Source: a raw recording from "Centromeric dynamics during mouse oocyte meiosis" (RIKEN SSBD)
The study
A collection of confocal time-lapses of mouse oocytes in meiosis, on SUMO, PIAS ligases, Sgo2 and PP2A at centromeres, and on centromeric cohesion.

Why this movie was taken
It is one of several recordings of oocytes expressing mEGFP-tagged PIAS proteins (PIAS1, 2, 3 and 4), apparently made to compare where they localise. No treatment is stated. Left panel: fluorescence, a maximum projection of 17 planes 1.5 µm apart, so depth is lost. Green is mEGFP-PIAS1; magenta is not named for this set and is probably H2B-mCherry (chromosomes). Right panel: transmitted light, middle plane only. 0.128 µm per pixel, field 33 µm, so only part of the oocyte may be in view. 220 frames, about 2.99 min apart, 0 to 655.8 min; 111 are missing from this copy and are black. The meiotic stage at the first frame is not recorded. Jumps of the whole field are probably microscope re-centring. Images are smoothed, gamma 0.8, with one fixed contrast per channel; bleaching is uncorrected, so slow dimming is hard to interpret.
Question the movie was meant to answer (inferred): where is PIAS1 relative to the chromosomes, and does its location or amount change during the recording?

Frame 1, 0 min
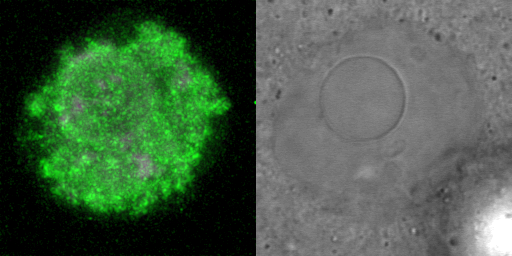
This is a fully grown mouse oocyte held in prophase I, its nucleus (the germinal vesicle) still a distinct compartment. The smooth, granule-poor nucleoplasm, roughly 25 µm across, contains one large round nucleolus of about 11 µm, and granular cytoplasm surrounds it. Its irregular, lobed outline could be an early sign of envelope breakdown, but one frame cannot establish that.

In oocytes generally, high cAMP keeps CDK1 inactive and maintains this arrest. Once CDK1 is activated, the envelope disassembles, the bivalents condense, a spindle forms, and homologues separate at anaphase I while cohesin at the centromeres, protected by Sgo2 and PP2A, holds sister chromatids together. PIAS1 is a SUMO E3 ligase that helps attach SUMO to target proteins, many of them nuclear. The recording can test whether it stays with the chromosomes once the nucleus opens.

For now mEGFP-PIAS1 is strongly nuclear: it fills the germinal vesicle with a fine, granular signal, while the cytoplasm is almost dark, as expected if the protein is imported and retained. The probable H2B signal is faint and patchy, consistent with chromatin not yet compacted into separate bivalents. PIAS1 overlaps some patches, but in a projection this does not show binding, and no centromere-like foci stand out.

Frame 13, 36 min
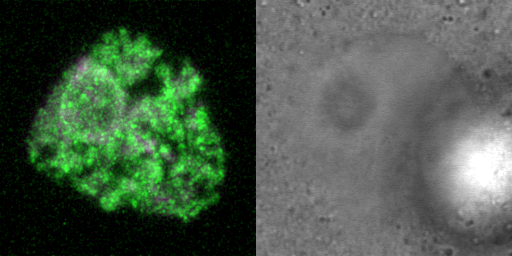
The oocyte has resumed meiosis, and its nuclear envelope is probably already leaking or opening by 36 min. The change speeds up: the nucleus looks nearly the same at 6 min, is more indented by 24 min, and by 36 min has an angular outline and a deep cleft, while its rim in transmitted light, crisp at 15 min, is mostly lost. This supports the earlier suspicion about the lobed outline. The nucleolus also seems to shrink from about 11 to 7–8 µm and lose its crisp edge, as expected if it is disassembling, although defocus and the nearby bright body blur the transmitted view.

PIAS1 passes from a fine, even granularity to coarse clumps separated by dark gaps, and also outlines the nucleolus. The probable H2B signal lies in short streaks and near that rim, which suggests chromatin compaction, but separate bivalents are not resolved. Most PIAS1 is still nuclear, yet the cytoplasm, flat until 24 min, is now faintly but clearly brighter even several micrometres from the nucleus. A first release of PIAS1 into a much larger volume fits this best, with the rest held on chromatin or a nuclear scaffold.

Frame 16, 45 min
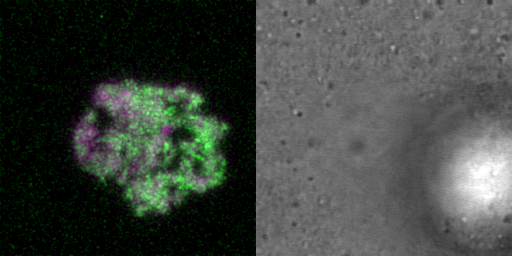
The oocyte is in germinal vesicle breakdown. The nucleolus has nearly gone: by 39 min only a dark spot of about 2 µm remains, and PIAS1 no longer outlines a rim. That speed fits dissolution under rising CDK1 activity, although a focal shift could contribute to its abrupt loss. The surrounding smooth region has also lost its clear border with the granular cytoplasm.

PIAS1 is partly released and partly held. Its territory contracts from about 25 µm across to roughly 20 by 17 µm and becomes ragged, with open gaps, and the signal summed over it falls by about half between 36 and 45 min. Over the same minutes the cytoplasm goes on brightening, so loss through a permeable envelope is a better explanation than bleaching. What stays behind has not spread out as a free protein would, so it is probably bound to chromatin or to a nuclear scaffold that is collapsing inward.

The probable H2B signal becomes more prominent, especially along one edge, and a compact patch borders a PIAS1-poor gap. This suggests continuing condensation, but individual bivalents and centromeric PIAS1 foci are still not resolved.

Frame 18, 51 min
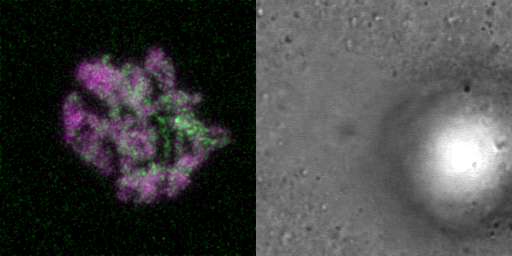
The oocyte is losing most of its concentrated nuclear PIAS1 as its chromatin condenses. Between 45 and 51 min PIAS1 dims sharply across nearly the whole territory, while the probable H2B signal strengthens. Such a fast, one-sided drop is hard to attribute to bleaching and continues the escape that began with envelope breakdown: the cytoplasm brightens a little further and by 51 min is as bright far from the chromosomes as beside them, as expected once the released protein has mixed into a much larger volume. Some degradation could add to the loss.

The chromatin now forms thick, fuzzy blocks a few micrometres wide, separated by clear gaps, probably condensing bivalents or groups of them. Their overall territory has stopped shrinking, at about 20 µm across, so this step is local compaction rather than further collapse.

The remaining PIAS1 is uneven. Weak grains overlie the chromatin, but a brighter patch and fine strands occupy an H2B-poor region on one side, suggesting that some is held on non-chromatin nuclear material. One bright dot there cannot be assigned to a centromere.

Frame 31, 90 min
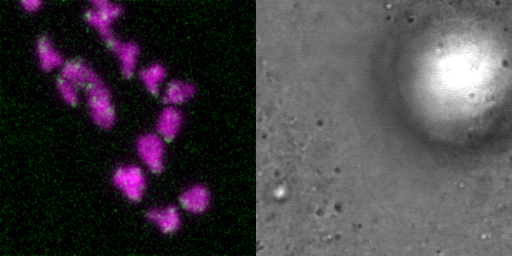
The oocyte has moved into prometaphase I: its chromatin has resolved into separate bivalents, and PIAS1 now marks small sites on them. The PIAS1 left in the H2B-poor region fades by 57 min and is almost gone by 63 min, so that non-chromatin retention was short-lived. The last nucleolar remnant also disappears by 57 min.

At 63 min the chromatin is still a cluster of joined blocks, beginning to elongate. By 90 min it has become compact bodies about 3–5 µm long, strung out in two loose files that leave the field. In mouse oocytes, microtubules growing after envelope breakdown push bivalents outward and arrange them around the young spindle, a likely cause here, though no spindle is resolved.

Weak PIAS1 foci appear on the bivalents, many at tips or edges. Mouse centromeres are near-terminal, so centromeric recruitment is plausible, but telomeres or chromosome axes would also fit without a centromere marker. Their emergence after near-loss argues for new binding or concentration, rather than just leftover nuclear protein.

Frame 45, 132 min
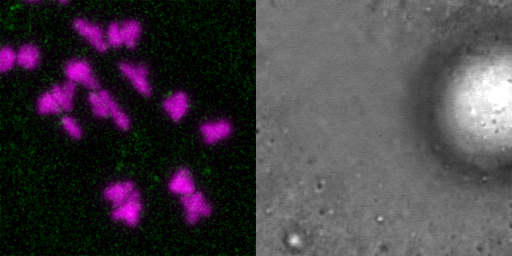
The oocyte continues through prometaphase I, and PIAS1 leaves the chromosomes as they are rearranged. Foci still sit at several bivalent tips at 96 min, but most have gone by 111 min and hardly any remain at 132 min. The recruitment proposed at 90 min was therefore brief. Bleaching is a poor explanation, because the weak signal between the chromosomes does not fade with the foci and seems, if anything, slightly higher. Release is more likely, perhaps through phosphorylation or loss of a binding partner. Faint off-chromosome patches at 132 min could be PIAS1 on the forming spindle, but they barely exceed noise.

The bivalents sharpen into rods, hearts and V- or Y-shaped bodies, consistent with further compaction and arms held by chiasmata. They also shift and re-pair with different neighbours, and the two files give way to scattered groups around a widening gap. Microtubule forces probably drive this. No metaphase plate has formed, and homologues have not visibly separated.

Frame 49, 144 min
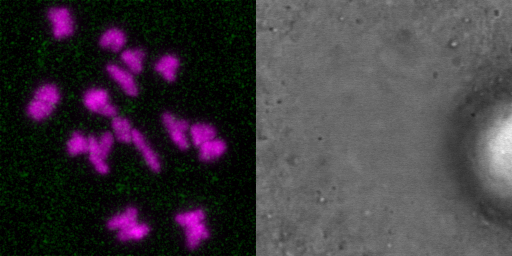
The oocyte remains in prometaphase I, its bivalents still being rearranged without forming a metaphase plate. Much of their movement is a shared shift of a few micrometres, from drift, re-centring or movement of the whole assembly. Relative movement remains once this is discounted: a forked bivalent, matched by shape, has left the central group by roughly 4 µm, and two previously separate bodies beside it now appear paired. Unequal, direction-specific motion suggests pushing and pulling by microtubules, probably through changing kinetochore or chromosome-arm contacts.

Several rod-like bivalents lie roughly parallel, and one slender rod about 6 µm long is now less overlapped by its neighbour. Tension along a developing spindle axis could align them, but others point elsewhere and homologues have not visibly separated.

PIAS1 has not returned to the chromosomes, and the last edge-associated spots are no longer clear. The faint off-chromosome patches do not keep recognisable positions, which weakens the spindle interpretation offered at 132 min.

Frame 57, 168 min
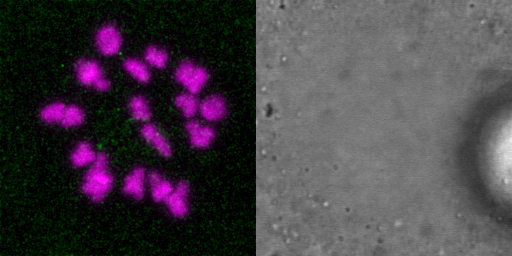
The oocyte is gathering its scattered bivalents into a ring, a more ordered stage of prometaphase I. Between about 153 and 165 min the two outlying groups draw in by several micrometres and neighbours spread along an arc. By 168 min most bivalents surround a chromosome-poor interior in an outline about 25 µm across, while two stay near the middle.

In other mouse oocytes, chromosomes move along the surface of a ball-shaped spindle to the rim of the future equator, forming the prometaphase belt (PMC12457643). An end-on or oblique view of that belt would fit, but so would a shell of chromosomes around a microtubule ball, since depth is lost.

The slender central rod shortens slightly and thickens, probably by tilting or relaxing, so stable tension along the axis suggested at 144 min now looks less likely. Homologues have not visibly separated.

PIAS1 has not returned to the chromosomes, but from 159 min it forms grains and short curved strands inside the ring that persist in every frame and stand well above the background. This makes a real spindle-associated structure likely, either fibres or microtubule-organizing material, although neither is labelled.

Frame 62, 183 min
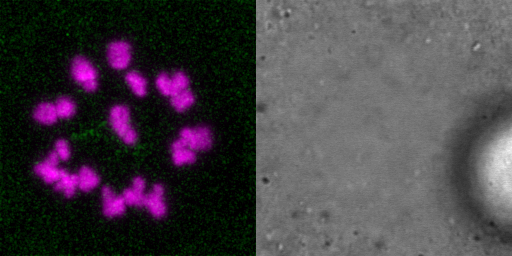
The oocyte holds its bivalents in the prometaphase ring without converting it into a metaphase plate. After the shared shift is removed, the ring and its central bivalents appear to turn together by roughly 10–15°, so the bivalents are probably linked through one microtubule assembly, although rotation of the whole oocyte is possible.

Local rearrangement continues. The crowded group on one flank of the ring opens between 174 and 183 min into a chain of about four bodies, while a small bivalent closes on its neighbour across the ring. The two central bivalents go from end to end to overlapping. This could be sliding or tilting in depth, and nothing shows that they have joined.

PIAS1 remains off the chromosomes, but the haze inside the ring now includes short strands, one about 5 µm long at 183 min. This favours spindle fibres or associated material over noise, though the signal is still weak and without a tubulin marker the structure is unidentified.

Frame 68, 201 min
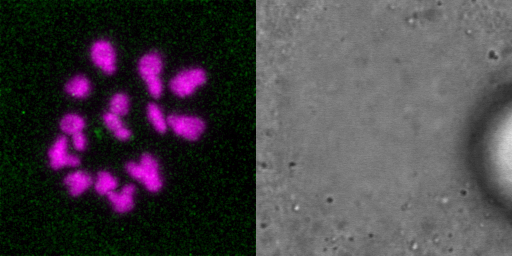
The oocyte is still in prometaphase I, rearranging its bivalents within the ring rather than aligning them on a metaphase plate. The ring narrows slightly, from about 23 to 20 µm across, while crowded groups on its flanks loosen into more separate bodies and a slender bivalent now lies toward the interior. Microtubules probably keep shifting chromosomes along and across the young spindle before stable biorientation, although in a projection some of this could be tilting. The central bivalents go from overlapping to end to end with a bend, as expected if they slide past one another without joining. Homologues have not visibly separated.

PIAS1 has not broadly returned to the chromosomes; isolated specks at bivalent edges are too few to show recruitment. Inside the ring its strands have given way to one irregular patch about 2 µm across near the central bivalents, with fainter signal beside it. Mouse oocytes break up their microtubule-organizing centres and then merge them again as two poles form (PMC4501430), and in another PIAS1 oocyte of this set faint patches scattered around the belt gather into two spots on opposite sides of it. Spindle-pole material is therefore a good candidate here, with this pole seen roughly end-on, but without a pole marker an aggregate remains possible.

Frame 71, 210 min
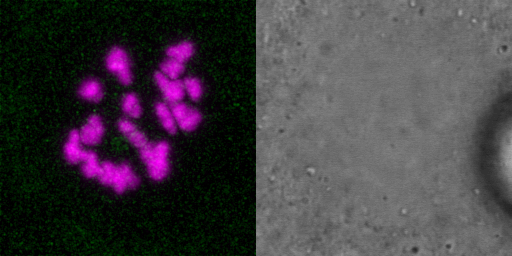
The oocyte remains in prometaphase I, drawing its bivalents into crowded chains instead of spacing them around the ring. The ring shortens slightly, from roughly 22 to 20 µm in its longer dimension. By 207 min separate bivalents along one arc have closed into a nearly continuous chain, and an opposite flank is also crowded, where a small body has become distinct. Microtubule forces probably drive this regrouping, although tilting or rotation of the assembly could make bivalents overlap in projection.

The central pair separates by 210 min, supporting the view that these bivalents were never joined. The slender one, about 5 µm long, now meets or overlaps a large flank bivalent. Nothing shows stable biorientation or homologue separation.

PIAS1 makes brief specks on the slender bivalent at 207 min, but they do not persist. Its interior patch does, loosening from about 2 to 3 µm across beside that bivalent. Persistence with a changing outline fits microtubule-organizing material being reshaped at a young pole, although an aggregate cannot be excluded.

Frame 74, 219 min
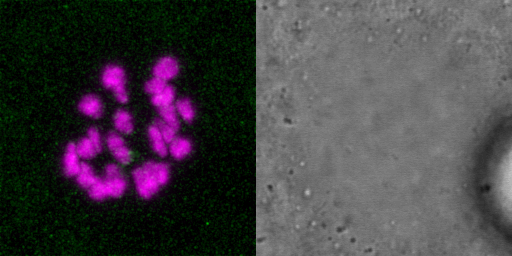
The oocyte remains in prometaphase I, and its PIAS1 patch is not fixed to any one bivalent. Relative to the chromosome assembly the patch shifts only about 1 µm in 9 min, while the slender interior bivalent shifts about as far the other way. The patch therefore starts on one side of that bivalent, lies against it at 213 min, and by 219 min sits at its opposite edge, partly overlapping one tip, as a more compact spot about 2 µm across. The overlap does not show centromere binding. Keeping its place in the assembly while a chromosome slides past suits pole material near the spindle axis better than a freely drifting aggregate.

The slender bivalent also separates from the large flank body, so their contact at 210 min was probably overlap or transient. The opposite flank rearranges into a longer file, with one rounded bivalent now distinct, while the ring shortens slightly to about 19 µm. Microtubules are probably still reshuffling unstably attached bivalents; no metaphase plate or homologue separation is visible. PIAS1 has not broadly returned to chromosomes.

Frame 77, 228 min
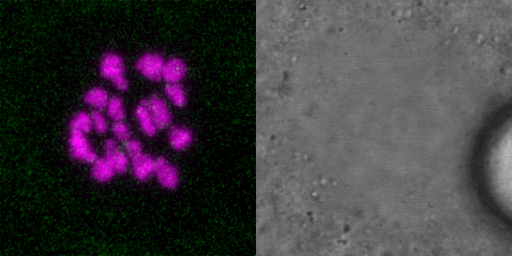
The oocyte is still in prometaphase I. It is breaking up its crowded chains of bivalents and filling the ring's interior, but it has not formed a metaphase plate. After the shared shift is discounted, the long flank file noted at 219 min opens into a group of rounded bivalents and a separate pair of parallel rods. A broad block at one end of the ring resolves into at least two bodies. Because this file dissolves within 9 min, those contacts were probably crowding or overlap rather than stable links.

Several smaller bodies now form a loose line through the interior, and the assembly narrows slightly, to about 18 by 16 µm. Microtubules may be starting to draw bivalents inward, though a tilting ring would look similar. The slender interior bivalent is no longer recognisable with confidence. Homologue separation is not evident.

The PIAS1 patch is still there, now partly hidden between and over interior bivalents. It is smaller and fainter, just under 2 µm across, and lies within about 1 µm of its earlier place in the assembly, which again fits slowly dispersing pole material. A lone speck on one rounded bivalent does not show recruitment.

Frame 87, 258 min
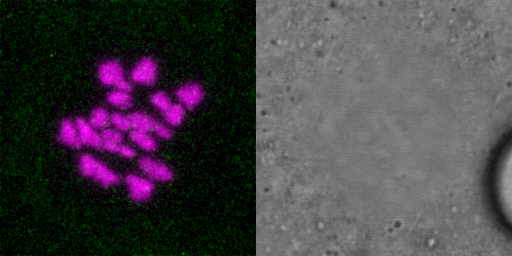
The oocyte is still in prometaphase I, but its bivalents are losing their ring arrangement and beginning to share an orientation, which could mean the spindle is becoming more clearly bipolar. Between 228 and 243 min the interior bivalents mostly regroup. By 249–258 min several have become slender, nearly parallel rods, and gaps separate them from the outer groups. Their long axes swing by roughly 30°, and some outer bivalents align similarly. Bivalents at opposite ends of the assembly do not all turn together, so this is not simple rigid rotation.

Opposing microtubule pulls on homologues probably stretch and align the rods, although tilting in depth may contribute. The central band is not a metaphase plate: its bivalents lie largely along the band, whereas a plate would lie across their pulling axis. Outlying bivalents remain several micrometres away, and homologue separation is not evident.

The PIAS1 patch inside the assembly fades over the same minutes. It holds its place at 234–240 min while shrinking to about 1.5 µm, breaks into scattered grains at 243 min, and is no longer detectable by 258 min. In another PIAS1 oocyte of this set the paired spots flanking the chromosomes also vanish during prometaphase, so this association seems to belong to the early spindle. No lasting chromosome recruitment is seen.

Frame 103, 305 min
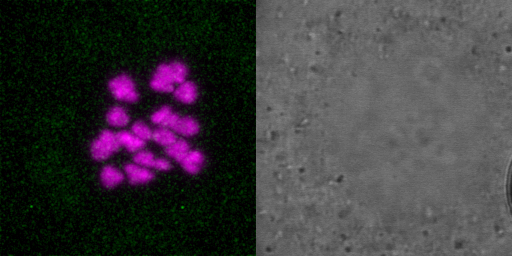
The oocyte remains in prometaphase I, drawing its outlying bivalents closer without building a metaphase plate. The assembly narrows from about 19 by 19 to 15 by 17 µm. One side bivalent moves early toward the two at the near end, and two bodies there overlap by 281 min. At the opposite end, a heart-shaped bivalent moves inward by roughly 3 µm relative to its neighbours between 290 and 305 min. This uneven timing suggests individual capture and transport by microtubules.

Most elongated bivalents keep a similar oblique orientation, which supports an emerging common pulling axis. The central rods repeatedly overlap and look shorter by 305 min, however, so tension is probably not yet stable, although tilting could contribute. An elongated end body becomes two-lobed at 281 min and two bodies by 290 min. Two bivalents sliding apart is likelier than isolated homologue separation, but the projection cannot decide.

PIAS1 does not reaccumulate on chromosomes; its few specks are off-chromosome and fleeting.

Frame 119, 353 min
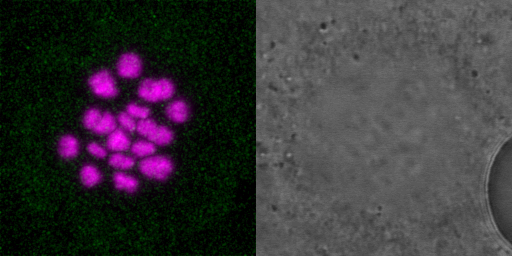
The oocyte still shows no homologue separation at roughly 5 h after envelope breakdown, but its bivalents have spread from touching files into a rounded, more evenly spaced group. The assembly widens from about 15 by 17 to 17 by 18 µm, so the earlier narrowing was not steady progress toward compaction. About 16 bodies are distinguishable, a few two-lobed and perhaps overlapping pairs, which is compatible with the 20 bivalents expected in mouse.

Small interior rods mostly keep the oblique orientation, while many peripheral bodies look rounded, possibly because they lie end-on. Spindle microtubules probably redistributed them, though tilting could contribute. A side-on plate is absent, but a disc viewed along the spindle axis could look like this; earlier notes ruled out a metaphase plate too firmly from a projection.

The group's shift of about 3 µm is largely shared with the large smooth body beside it, so it is mostly whole-field or whole-oocyte movement. PIAS1 remains diffuse and near noise, with no chromosome recruitment.

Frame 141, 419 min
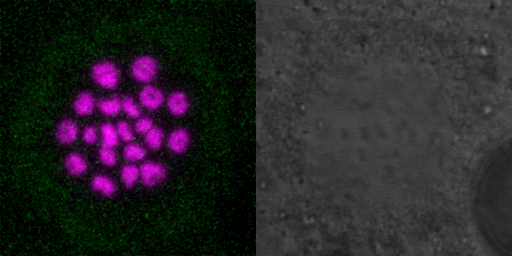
The oocyte has probably reached metaphase I or is close to it, with its bivalents spread in a disc seen along the spindle axis. Little changes by 365 min, but by 419 min the touching pairs have resolved into about 20 mostly separate bodies, matching mouse's 20 bivalents. Their territory remains about 17 by 18 µm, so they have spaced out within it. Many outer bodies are round and a few have paler centres, as expected for bivalents viewed end-on. The central bivalents also appear together as dark spots in the single transmitted plane, within a granule-free zone that probably marks the spindle; similar depth favours a plate over a shell.

The inner rods lose their shared oblique orientation, so the in-plane pulling axis proposed at 258–305 min now looks doubtful. No second chromosome set is visible, although separation along the viewing axis could be hidden and twenty post-anaphase dyads would give the same count.

PIAS1 remains near noise, without detectable chromosome recruitment.

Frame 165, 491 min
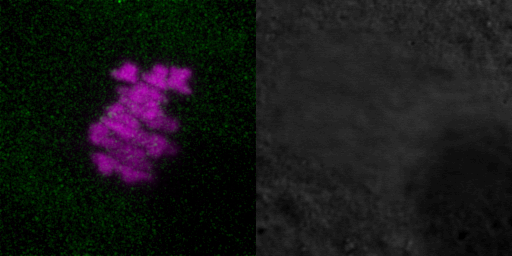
The oocyte is probably in metaphase I, its whole plate turning from an end-on toward a side-on view. Little changes by 455 min, but by 467 min inner bodies lengthen and overlap in rows. By 491 min they merge into an oblique band of roughly 16 by 10 µm. Many bodies lie across the band, with narrowed ends on both flanks, as expected for bivalents stretched between opposite poles. This strengthens the end-on plate reading at 419 min and makes twenty post-anaphase dyads unlikely. Spindle rotation or rolling of the oocyte could cause the turn; the neighbouring smooth body also shifts in appearance, so the movie cannot separate them.

The band is still too broad and overlapping to show whether homologues have begun to part, and no two sets are distinct.

PIAS1 is probably starting to return to the chromosomes. Until about 460 min they are no brighter than the cytoplasm around them, and often slightly darker; from about 473 min they become brighter, with weak grains over the chromatin and near both flanks at 491 min. Bleed-through is a poor explanation, because the H2B signal dims over the same minutes. Centromeric return is possible, since centromeres face the poles, but overlap in projection still prevents placing the grains.

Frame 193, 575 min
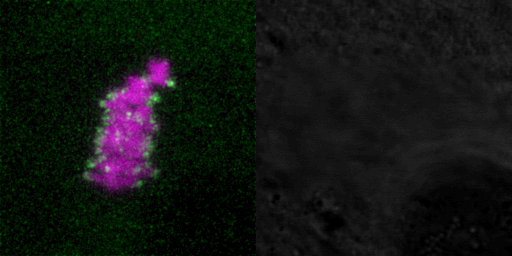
The oocyte is recruiting PIAS1 to its bivalents, almost certainly at or close to the centromeres, while they form a tight metaphase I plate seen side-on. The build-up is gradual. PIAS1 shows only faint edge grains at 506 and 518 min, small foci on both flanks by 530–536 min, and bright ones by 557 min; individual foci roughly double in brightness between 518 and 575 min. They line both pole-facing flanks, mostly at chromatin tips or just beyond them. In metaphase I, homologues' centromeres face opposite poles, so this paired pattern fits centromeres or kinetochores far better than chromosome axes. Foci outside the H2B-rich chromatin make bleed-through unlikely, and bleaching cannot produce a rise.

The plate is about 16–17 µm long. It narrows from roughly 10 to 7–8 µm by 518 min, probably through improved alignment and completion of its turn, and then holds that width, so most of the PIAS1 arrives after the plate has tightened. One bivalent juts from one end, with a strong PIAS1 focus at a corner.

No midline gap shows homologues parting. Stable kinetochore tension, falling CDK1 activity before anaphase, or simply time in metaphase could promote recruitment, but the movie reports none of these causes.

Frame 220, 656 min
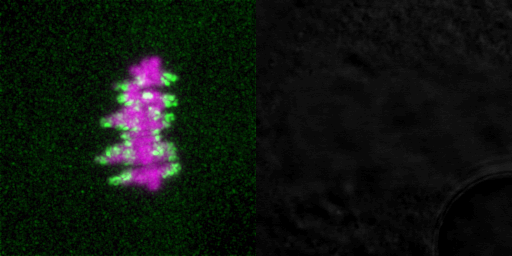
The oocyte keeps loading PIAS1 at its centromeres while its metaphase I plate holds a nearly constant width. The foci brighten steadily through 602 min to 656 min, when many are two-lobed or ring-like, about 1–2 µm across, and the brightest reach the display limit. These shapes could be paired sister centromeres, although kinetochore and pericentromeric chromatin cannot be separated without a marker.

The jutting bivalent lines up with the end of the plate by about 596 min. The plate's H2B-rich core stays about 5.5–6 µm wide, and the typical distance between PIAS1 foci and the midline does not grow. Single bivalents do reach further toward the poles: their PIAS1-capped tips stick out at 632 min, less so at 638 min, and again at 656 min, when the widest pairs are roughly 10 µm apart. Fluctuating microtubule pull on bivalents that are already bioriented would do this; it is not a progressive stretching of the whole plate. One bright focus near the midline may belong to a bivalent tilted in depth.

Chromatin still bridges the midline, so homologues have not visibly separated about 10 h after envelope breakdown. Two other PIAS1 oocytes of this set entered anaphase I about 6.5–7.5 h after breakdown, so this one is late or blocked. Accumulation that has now lasted about two hours of metaphase weakens the guess that falling CDK1 activity drives it; gradual recruitment during metaphase fits better.

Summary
The mouse oocyte leaves prophase arrest, condenses its chromosomes and builds a metaphase I plate, without visible homologue separation by 656 min. PIAS1 fills the germinal vesicle at 0 min. The envelope becomes leaky between 24 and 36 min, when PIAS1 first brightens the cytoplasm; by 51 min the nucleolus has nearly dissolved, chromatin is condensing and most concentrated PIAS1 has been released. By 90 min separate bivalents carry weak PIAS1 foci, which are almost gone by 132 min.

From 168 to about 228 min the bivalents form a changing ring, as in the prometaphase belt of other mouse oocytes (PMC12457643). From 159 to about 243 min faint PIAS1 strands inside the ring gather into one patch and fade, probably early spindle-pole material. The bivalents then regroup, and about 20 bodies are spread out by 419 min, probably a plate seen end-on. This turns side-on by 491 min and tightens by 518 min. PIAS1 builds up on both pole-facing flanks from about 520–530 min and strengthens steadily to 656 min, when chromatin still bridges the midline. Spindle microtubules probably drive these movements and kinetochore tension stretches the bivalents, but neither is labelled.

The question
The movie answers it partly. PIAS1's location clearly changes: nuclear at 0 min, mostly released into the cytoplasm by 51–63 min, in weak foci on bivalents at 90 min, absent or near noise on chromosomes for most of prometaphase, slightly enriched there from about 473 min, then concentrated at pole-facing bivalent tips at 530–656 min. The late foci are almost certainly centromeric or close to it, but without a marker, kinetochore and pericentromeric chromatin cannot be told apart; the 90 min foci are less certain. Two other PIAS1 oocytes of the set also gain chromosomal foci late in meiosis I, before or at anaphase, and keep bright foci afterwards. The early foci are not clearly repeated in those two. Local amount rises late, which bleaching cannot explain. Total amount is not established: the cytoplasm also brightens slowly over the recording, so continuing expression of the tagged protein could contribute, although the foci rise far more than the cytoplasm. Anaphase is not seen in this oocyte.

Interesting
1. PIAS1 is on the chromosomes at about 90 min and again from about 473 min, strongly from 530 min. Binding sites may be switched by phosphorylation, SUMO or tension. I am confident of the late phase, which other oocytes share; the early one is clear here but may not be general. Test: image with a centromere marker, then inhibit CDK1, Aurora kinases or SUMOylation, or release tension with nocodazole, at each stage.

2. Faint PIAS1 inside the ring gathers from strands into a patch that keeps its place while bivalents move past it. In another oocyte scattered patches gather into two spots about 21 µm apart on opposite sides of the belt, much as microtubule-organizing centres merge into poles (PMC4501430). Confidence in a pole-linked structure is moderate. Test: image with a pole marker such as Cep192, and add monastrol.

3. Late foci are often two-lobed or ring-like, and some sit just beyond H2B-rich chromatin. They could be paired sister kinetochores or a pericentromeric shell near Sgo2–PP2A. Confidence in the shapes is moderate, in their identity low. Test: super-resolution with kinetochore markers, Sgo2 and Rec8, and PIAS1 depletion scored for cohesion.

4. Homologues remain joined about 10 h after envelope breakdown, whereas two sister oocytes with the same protein divided after roughly 6.5–7.5 h. PIAS1 expression therefore does not block anaphase in every oocyte; a higher dose, imaging stress or checkpoint activity could explain the delay here, with low confidence in any cause. Test: compare anaphase timing with uninjected, mEGFP-only and ligase-dead PIAS1 oocytes, with and without an Mps1 inhibitor.

